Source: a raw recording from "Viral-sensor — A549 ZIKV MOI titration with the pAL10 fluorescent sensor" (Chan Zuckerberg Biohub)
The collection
Live human lung adenocarcinoma A549 cells carrying a fluorescent Zika-virus sensor were filmed on a Dragonfly confocal, in one uninfected well and in wells given Zika virus at MOI 0.2, 1 or 5 (16 fields per condition). It is part of a viral-sensor timelapse effort.

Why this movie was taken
It is one field of the uninfected control, well 03, for comparison with the infected wells. Left: pAL10 fluorescence (white), shown as the archive's projection, which may not span the cells' whole depth. Right: label-free phase of the same field, one plane. From general knowledge, not the record, such sensors are anchored in the endoplasmic reticulum and move into the nucleus when the viral protease cuts them. 100 frames, 30 min apart, 0 to 49.5 h after the first frame; time since infection is not recorded. 0.412 µm per pixel. Contrast is fixed, gamma 0.7; the brightest parts can saturate. Bleaching, drift and focus are uncorrected. Fields of one well may overlap. The movie was not chosen for any event.

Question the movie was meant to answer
Without added virus, where is the sensor signal in the cells, and do its distribution and brightness, or the cells' number, shape and position, change over about two days?

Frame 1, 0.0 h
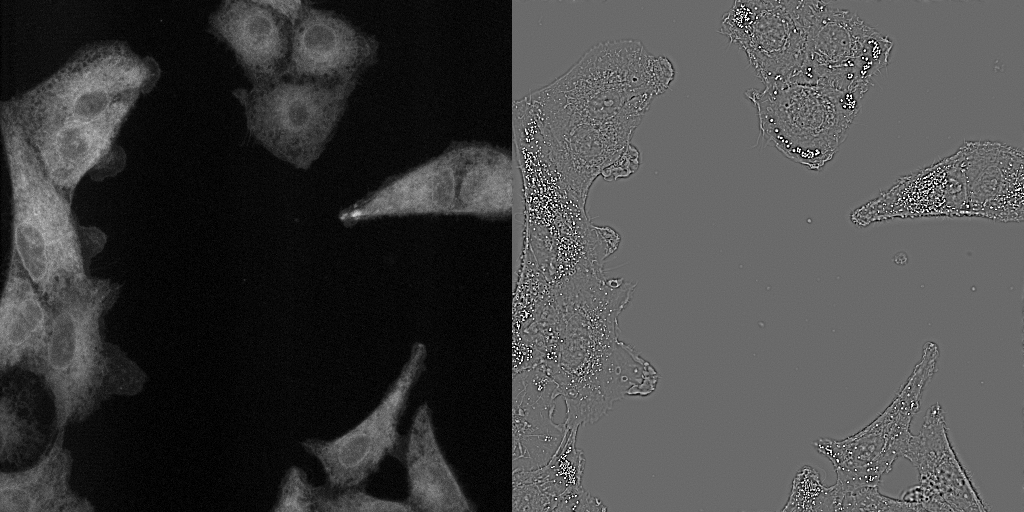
These A549 lung adenocarcinoma cells carry pAL10, a reporter built to reveal Zika infection. Sensors of this type are generally tethered to the endoplasmic reticulum, whose membrane is continuous with the nuclear envelope. When the viral protease cuts the tether, the freed fluorescent part moves into the nucleus. No virus was added here, so the field tests how stable the uncut pattern is while cells crawl, divide and crowd over two days.

The sensor is now in the pattern expected of an intact, ER-held reporter: it fills the cytoplasm as a fine mesh, densest around the nucleus, and outlines several nuclei with a bright rim. Nuclei are dimmer than the surrounding cytoplasm but not empty; that residue could be light from ER above and below them in the projection, or a small uncut-independent nuclear pool. Expression varies between cells, and one rounded profile at the edge of the left-hand group is nearly dark.

The cells are sparse, spread and attached, in small islands with open substrate between them. Those in the left-hand group push thin, sensor-poor lamellipodia into the free space, probably because ER largely stays out of these actin-driven sheets. Phase shows refractile granules, probably lipid droplets or vesicles, clustered in some cells.

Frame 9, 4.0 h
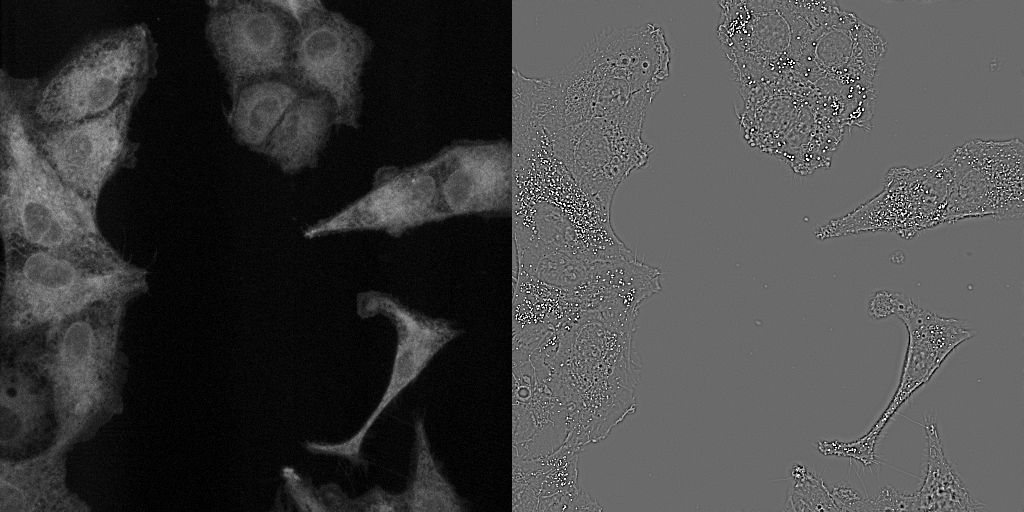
The uninfected cells are proliferating and crawling while the sensor stays in its uncut pattern. The lowest cell of the upper island divided: it was round by 0.5 h, elongated with a blebbing surface at 1.5 h, and two daughters by 2.0 h, which spread again over the next two hours. Rounding needs loosened adhesions and a stiffened actomyosin cortex. The nuclear envelope normally breaks down in mitosis, merging nuclear and cytoplasmic space, so a division could briefly mimic sensor redistribution. By 4.0 h both daughters again show rimmed nuclei, as ER-derived membrane re-forming the envelope would produce.

The spindle-shaped cell left its neighbours, its nucleus advancing roughly 40 µm, and now drags a thin tail behind a forked front, suggesting slow rear release. In the left-hand island, lamellipodia came and went, and one corner sharpened into a spiky point; the bright sensor spots there were transient. The nearly dark profile now shows a nucleus-like outline, so it is probably a low-expressing cell.

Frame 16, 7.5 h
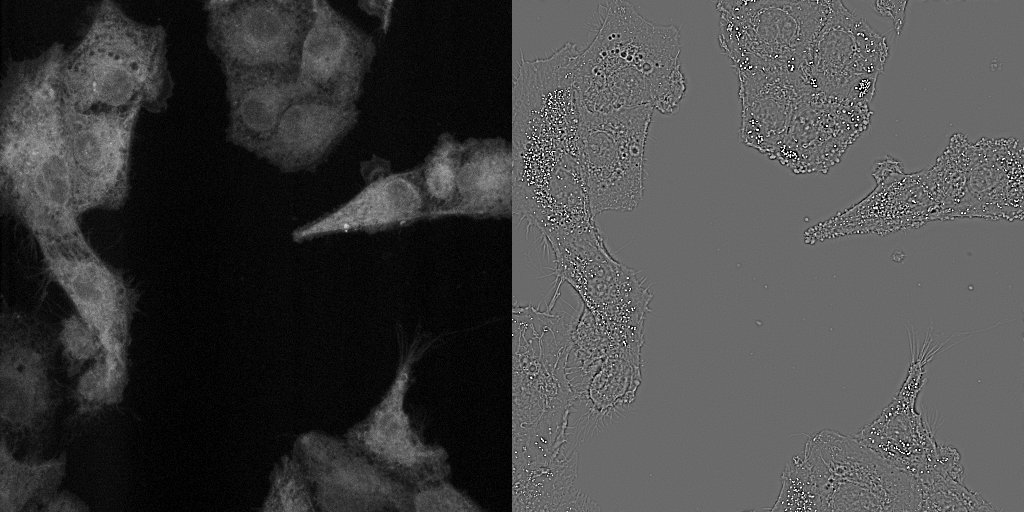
The cells keep cycling between protrusion and rear release, two more divide, and the spindle-shaped cell has reversed its polarity. Its long tail snapped in by 4.5 h. The opposite end briefly extended, then the body elongated back toward the lower cells, reaching them by about 6.5–7.0 h. Its former front is now a rear trailing retraction fibres, so the tail's release did not commit it to its earlier direction.

In the left-hand group, one cell withdrew its tapered end between 4.5 and 5.0 h, opening a notch. The cell beside the dim one drew in around an irregular dark centre at 7.0 h and is two compact bodies at 7.5 h, so this is a division rather than simple retraction. The pointed cell probably divided too: at 6.5 h it had shrunk back, leaving retraction fibres and holding bright sensor against a dark zone, and by 7.0 h two bodies lay there, the outer re-extending the old point and showing a rimmed nucleus at 7.5 h. In both, the dark zones are probably condensed chromosomes and spindle excluding ER, the opposite of cleavage.

Sensor-excluding vacuoles multiplied in the uppermost left-hand cell; its ruffling edge makes macropinocytosis plausible but unproven.

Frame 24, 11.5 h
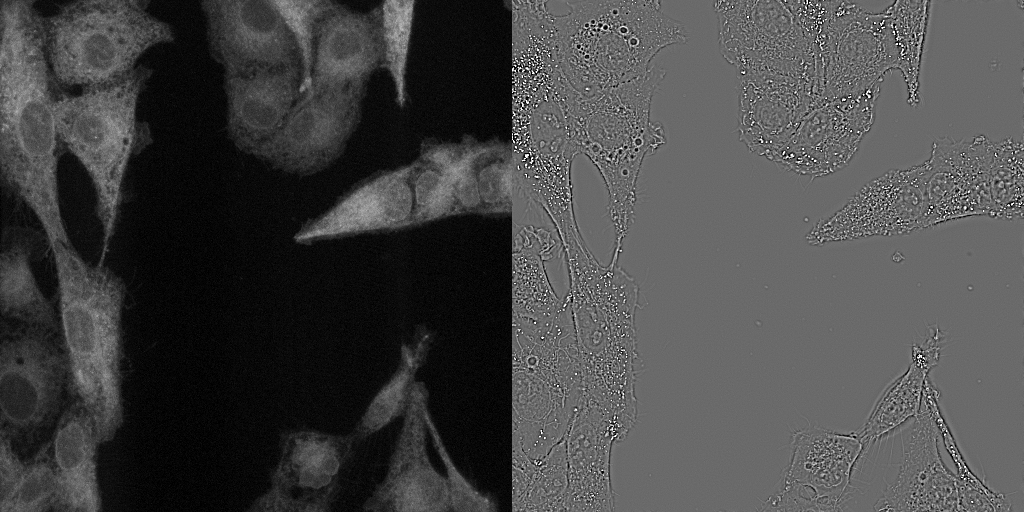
The left-hand group is loosening without breaking up, while divisions continue in the other groups. Its cells pull apart along their sides while their ends stay attached. The cell below the vacuolated one extended toward its lower neighbour by 9.5–10.0 h as a slit opened beside it. By 11.0 h the slit was a wide gap bordered by a stretched cell body and a thin tether. Probably contractile pull outcompetes lateral contacts while end contacts, perhaps cadherin-based, hold. The two daughters beside the dim cell regained rimmed nuclei by 8.5 h.

At the upper island, a strongly expressing cell has moved in along its outer side, led by a blunt end that tapered to a point by 11.5 h. A second bright process has wedged between or over island cells.

In the bottom cluster, a spread cell drew in at 10.0 h and was two round cells at 10.5 h. By 11.0 h one daughter sat beside its retraction fibres with a bright lobed centre, and the other had become a small spindle that climbed toward the tip of the older spindle-shaped cell, itself thinned to a strand. The pointed cell's neighbour also divided: sensor ringed a dark bar at 9.5 h, and an extra nucleus followed.

Most visible interphase nuclei remain dimmer than the cytoplasm and rimmed, including the low expresser's, so cell stretching has not mimicked cleavage.

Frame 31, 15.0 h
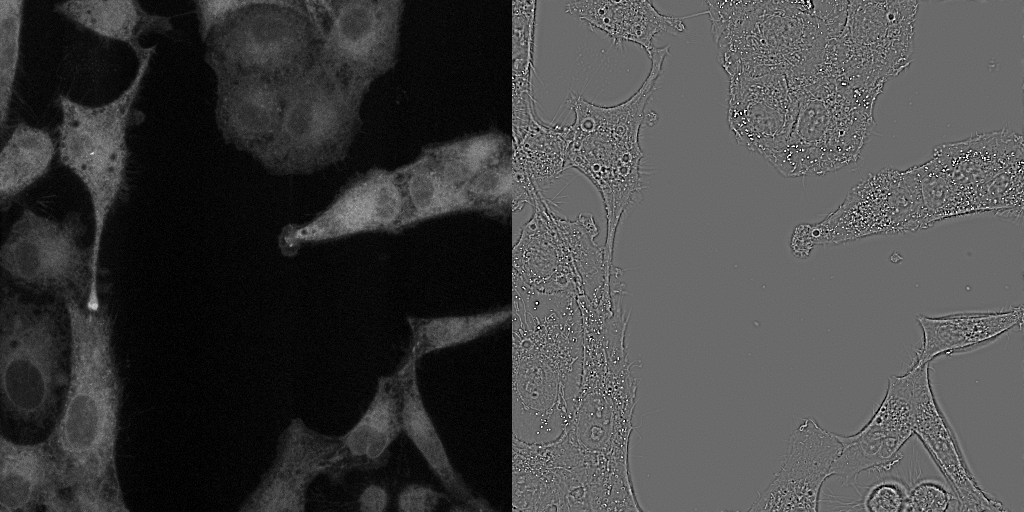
Two more divisions interrupt the crawling, and the sensor returns to its uncut pattern after the one that can be followed. The uppermost vacuolated cell pulled in by 12.5 h and was two rounded daughters by 13.0 h, so its vacuoles did not stop it dividing. By 14.0 h they had re-spread and separated, and the one that settled against the left-hand cells showed a rimmed nucleus. A new pair of round cells at 15.0 h marks another division in the bottom cluster.

In the loosening left-hand group, end contacts yield too: the elongated cell's tether came free around 14.5 h, its tip bright with sensor, and had withdrawn by 15.0 h. Its neighbour still strains on a thinning tail. That cell's tiny bright speck over its nucleus, perhaps an aggregate, is not the diffuse nuclear filling expected of cleavage.

The small spindle-shaped daughter born at 10.5 h took over the outward position: it reached the tip by 12.0 h, held to the cluster by a thin tether at 12.5 h, then spread while still linked. The older spindle-shaped cell drew its strand back, so a newly divided cell became migratory within two hours. The process wedged into the upper island withdrew by 12.5 h.

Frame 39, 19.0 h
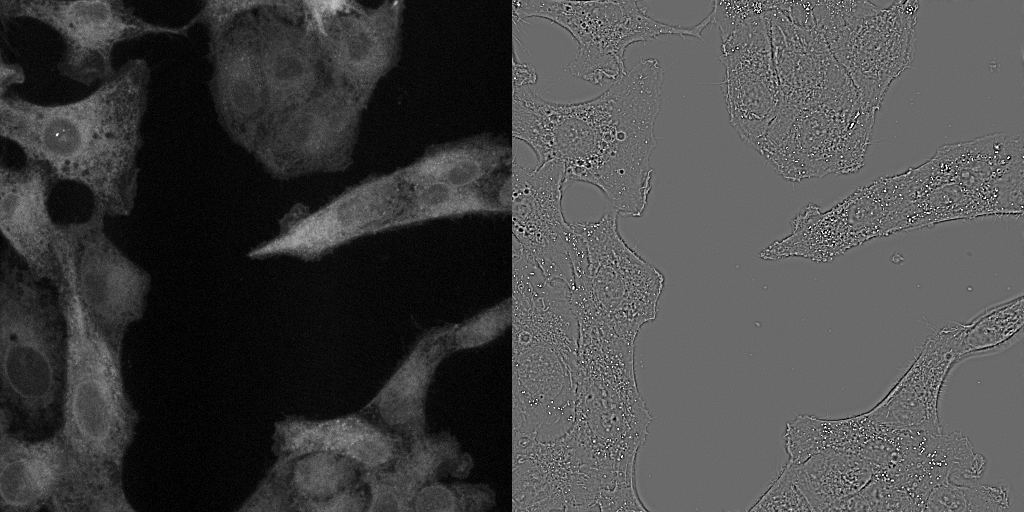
The uninfected cells are rebuilding contacts that earlier contraction had opened. The speck-bearing left-hand cell, itself vacuolated, lost its strained tail between 15.5 and 16.5 h; bright sensor specks at the former anchorage suggest that it tore off fragments, which faded from view by 17.5 h. The cell then broadened. The dim cell below spread outward and joined it by 17.0–17.5 h, turning the open gap into an enclosed hole that rounded and shrank from roughly 410 to 280 µm² by 19.0 h. Protrusion from the bordering cells, a contractile rim or both could draw it in, and nothing here separates them.

The bottom cluster has also compacted. Its rounded pair flattened by about 15.5–16.5 h, and the spindle-shaped strands merged into a more continuous group. The pointed cell alternated between a blunt, ruffling tip and a sharp one, ending slightly farther out.

Visible nuclei stay rimmed. The cell's speck now resolves as two, which move with its nucleus, so intranuclear or closely perinuclear aggregates are likely. Their punctate form still does not resemble diffuse sensor release.

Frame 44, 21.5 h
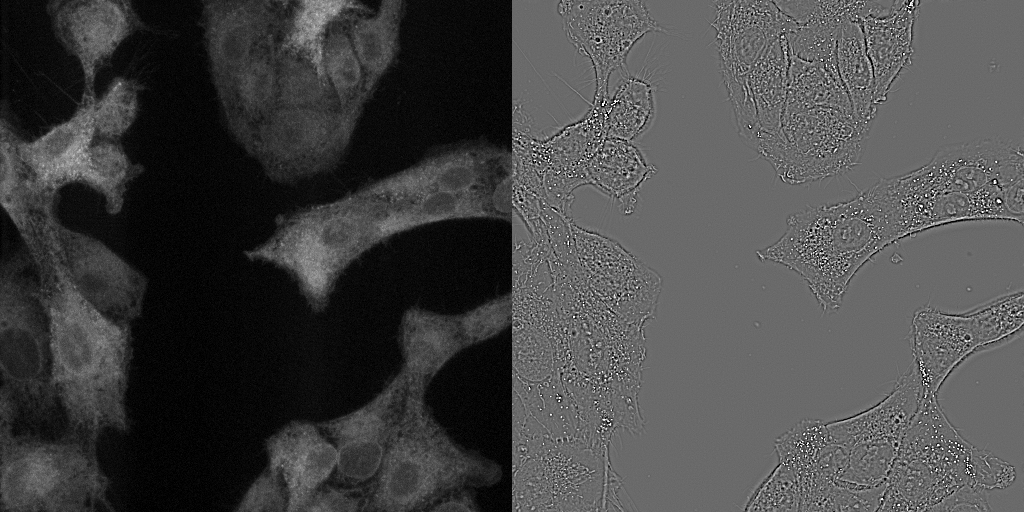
A burst of division now drives the shape changes, and the sensor returns to its uncut pattern in the daughters that can be followed. In the upper island, two cells had rounded by 20.0 h, formed two daughter pairs by 20.5 h and were flattening by 21.0 h. Their sensor surrounded dark centres at 20.0 h, probably chromosomes and spindle excluding ER; in other human cells the mitotic spindle sits in a zone largely free of ER, which packs around it (PMC9066052). By 21.5 h, one daughter near the outer edge has a rimmed nucleus again. Another cell was briefly round at the bottom cluster's margin at 20.0–20.5 h.

The vacuolated cell followed. Its nuclear outline blurred at 20.5 h, it drew inward leaving retraction fibres by 21.0 h, and two compact daughters lie beside a bright neighbour at 21.5 h. Its specks were gone by 21.0 h, fitting nuclear bodies that disperse in mitosis, though loss from view is possible. The hole beneath it opened again: its bridge thinned from 19.5 h and parted by 21.0 h as the cell pulled in.

The pointed cell grew a second point, perhaps competing fronts.

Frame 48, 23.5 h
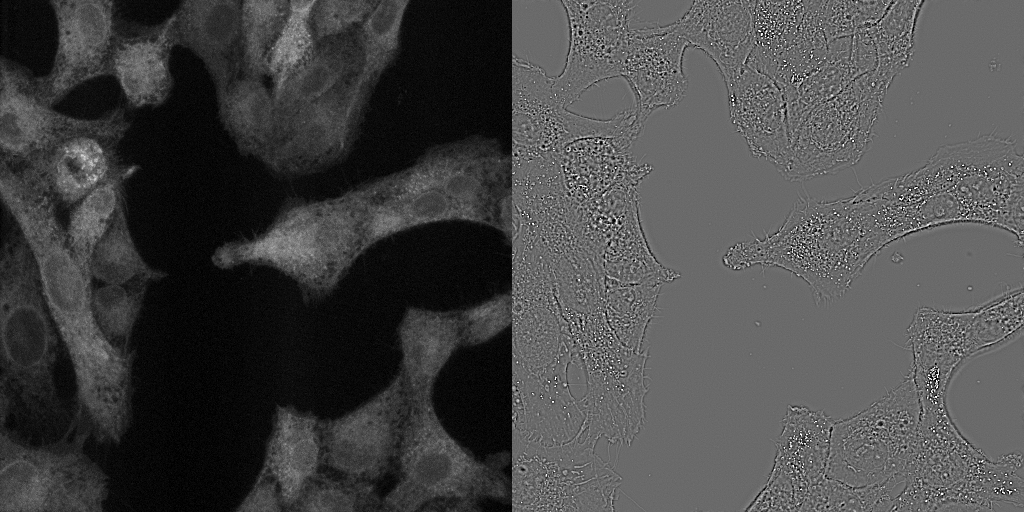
The division burst continues, and one cell next to the former hole shows how mitosis alone can remodel the sensor. The bright, granular neighbour of the vacuolated cell's daughters still had a rimmed nucleus at 23.0 h. By 23.5 h it is round, with concentrated sensor surrounding an irregular dark centre, probably condensed chromosomes excluding ER; rounding also thickens the cell, raising projected brightness. Cleavage should fill that region, not leave it dark. The dim cell below ran the sequence faster than it could be sampled: round with a dark centre at 22.0 h, two daughters by 22.5 h, re-spread with dim nuclei by 23.5 h.

The vacuolated cell's daughters separated. One crawled to the upper island, touching it by about 22.5–23.0 h; the other extended down to the dim daughters, nearly filling the gap. Its nucleus now contrasts little with its cytoplasm, perhaps because the cell is compact.

The pointed cell's brief side lobe at 22.0 h withdrew, and one blunt front now leads.

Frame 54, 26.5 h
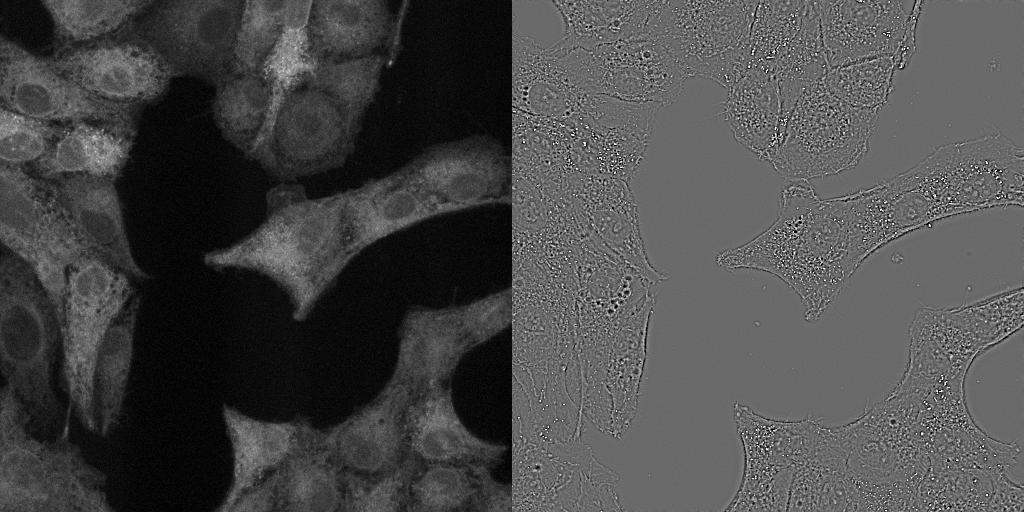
The bright mitotic cell divided and rebuilt its uncut sensor pattern within two hours, supporting the earlier chromosome-exclusion reading. It was two daughters by 24.0 h; nuclear outlines returned at 25.0 h, and both nuclei were rimmed by 25.5 h as the cells spread. Discrete nuclear specks appeared in one daughter, so such specks also occur after division without added virus. Bright cytoplasmic puncta in both could be ER-derived aggregates or lysosomal material. A cell at the outer edge of the bottom cluster also divided: it drew in at 24.5 h with sensor around a dark bar, leaving a fan of retraction fibres, and at 25.0 h two daughters were joined by a thin bridge, probably the late cytokinetic link.

The vacuolated cell's descendant slid about 30 µm down between its neighbours and now has a rimmed nucleus amid sensor-excluding vacuoles, so its earlier low contrast probably reflected compactness. A dim daughter sent up a thin arm at 24.0 h that broadened, helping to seal the outer edge. Above, another hole shrank steadily and closed by 26.0 h, through crawling, rim contraction or both.

The pointed cell now holds two tapered points and a thin ruffle toward the upper island, consistent with competing fronts.

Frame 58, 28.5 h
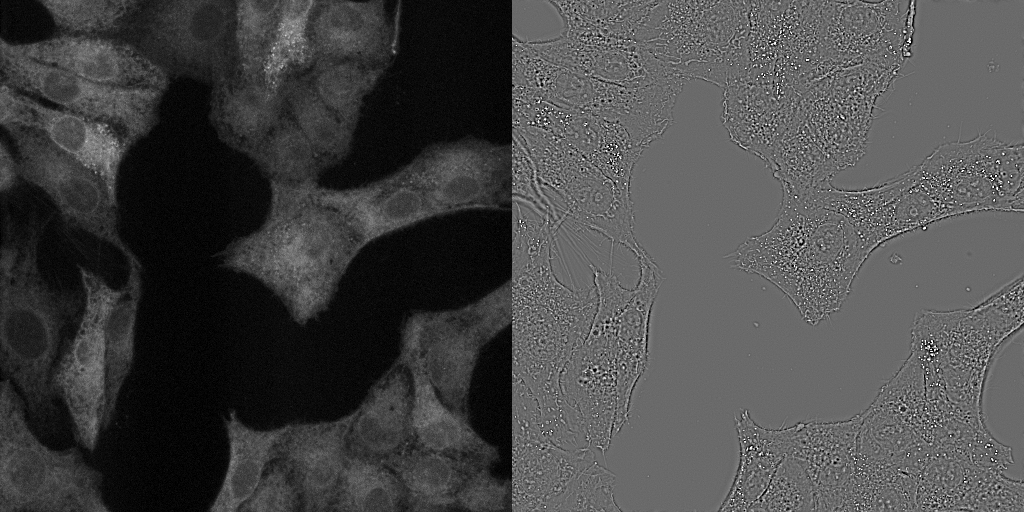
Division and crawling have joined two groups while tension pulls another apart. In the upper island, a weakly expressing cell rounded by 27.0 h, its sensor surrounding a dark bar that is probably aligned chromosomes. Two daughters were flattening at 27.5 h, and their spreading, together with the pointed cell's broadening front, bridged the gap by about 28.0 h. The pointed cell's ruffle toward the island has thus prevailed, while its outer tip retracted and left fine spikes.

In the left-hand group, a cell slid free slowly, then fast. A slit opened beside it by 27.0 h, it stretched into a band anchored at the outer corner with a thin tether below, and both were gone by 28.5 h. Straight retraction fibres and a thick edge near the field border suggest contractile recoil, perhaps with mitotic rounding. The dim cells still bridge the outer margin, so the gap is enclosed.

The punctate daughter keeps a rimmed nucleus, and its puncta remain cytoplasmic, so they still do not resemble cleavage.

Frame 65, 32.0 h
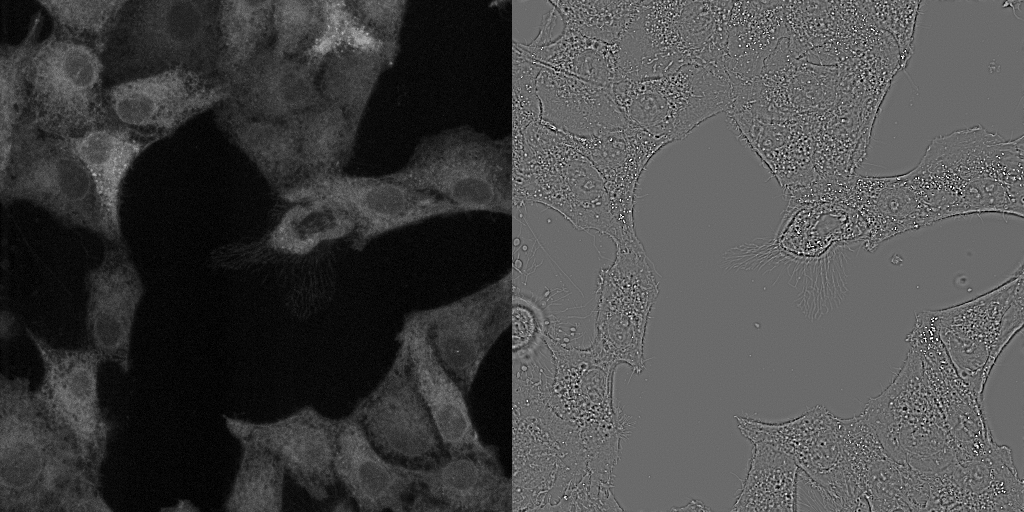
The pointed cell has stopped migrating and entered mitosis, abruptly ending its competition between fronts. This comes about 25 h after its probable last division at 6.5–7.0 h, so it has completed a full cycle while crawling under repeated imaging. It stayed spread until 31.0 h. By 31.5 h it had narrowed and its nucleus stood out darker, and by 32.0 h it had drawn into a compact body, leaving fans of retraction fibres across its former footprint. Faint sensor in these fibres suggests that thin, membrane-bound tethers retain some ER or cytoplasm. The irregular dark zone in its centre, with some sensor inside, probably marks condensed chromosomes and spindle, at a stage the image does not resolve. This is again exclusion, not the nuclear filling expected of cleavage.

In the left-hand group, a dim spread cell retracted around 29.0 h, and a round, faint cell has sat near its position since 29.5 h. That outlasts the divisions followed so far, so mitotic delay or dying detachment are both possible. Nearby, a bright cell slid down off its dim neighbour, which still bridges the margin.

Another left-hand cell extended and reached the upper island by 32.0 h. The punctate daughter keeps its rimmed nucleus.

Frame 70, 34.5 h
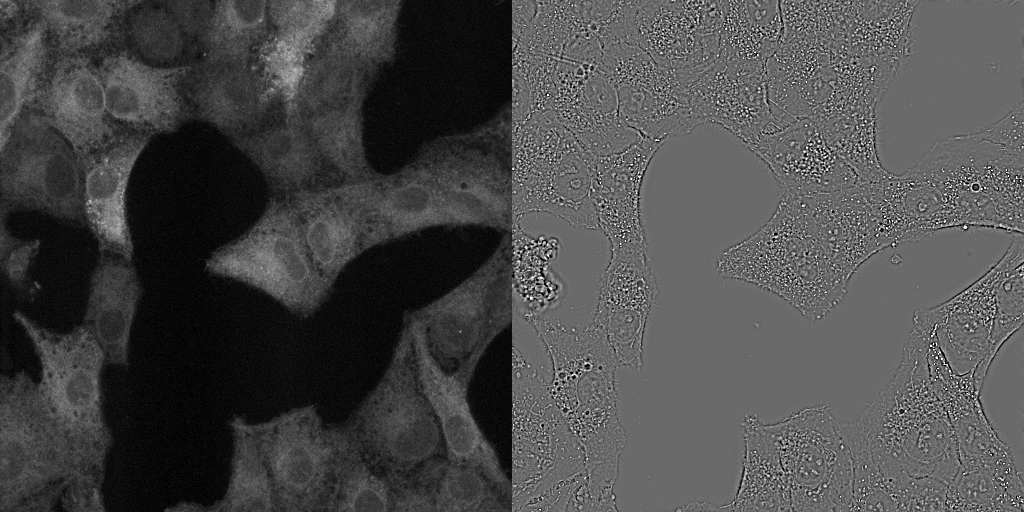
The pointed cell completed mitosis and regained its two-point outline almost at once, suggesting that its retraction fibres kept a memory of its former attachments. By 32.5 h two daughters were spreading, the outer one reaching along both fibre fans; in other cultured cells daughters re-spread along such fibres into the mother's footprint (PMC7614879). Both daughters had sensor-rimmed nuclei by 33.0 h, and the points filled into a broad sheet. The outer daughter's nucleus stays lobed, perhaps from uneven envelope reassembly or two closely apposed nuclei.

In the left-hand group, the long-rounded faint cell stayed smooth and round to 33.5 h, then became an irregular, heavily blebbed mass at 34.0–34.5 h. Dying cells bleb, but so do cells leaving mitosis, so this does not decide its fate. At the upper island's inner edge, a dim cell was round at 33.5 h and was flattening again at 34.5 h; two daughters cannot be made out.

The punctate cell's tail came off its dim neighbour around 33.0 h, curling at the tip. Both edges then re-extended and rejoined by 34.0–34.5 h, restoring the bridge. Its nucleus stays rimmed, so neither division nor detachment has mimicked cleavage.

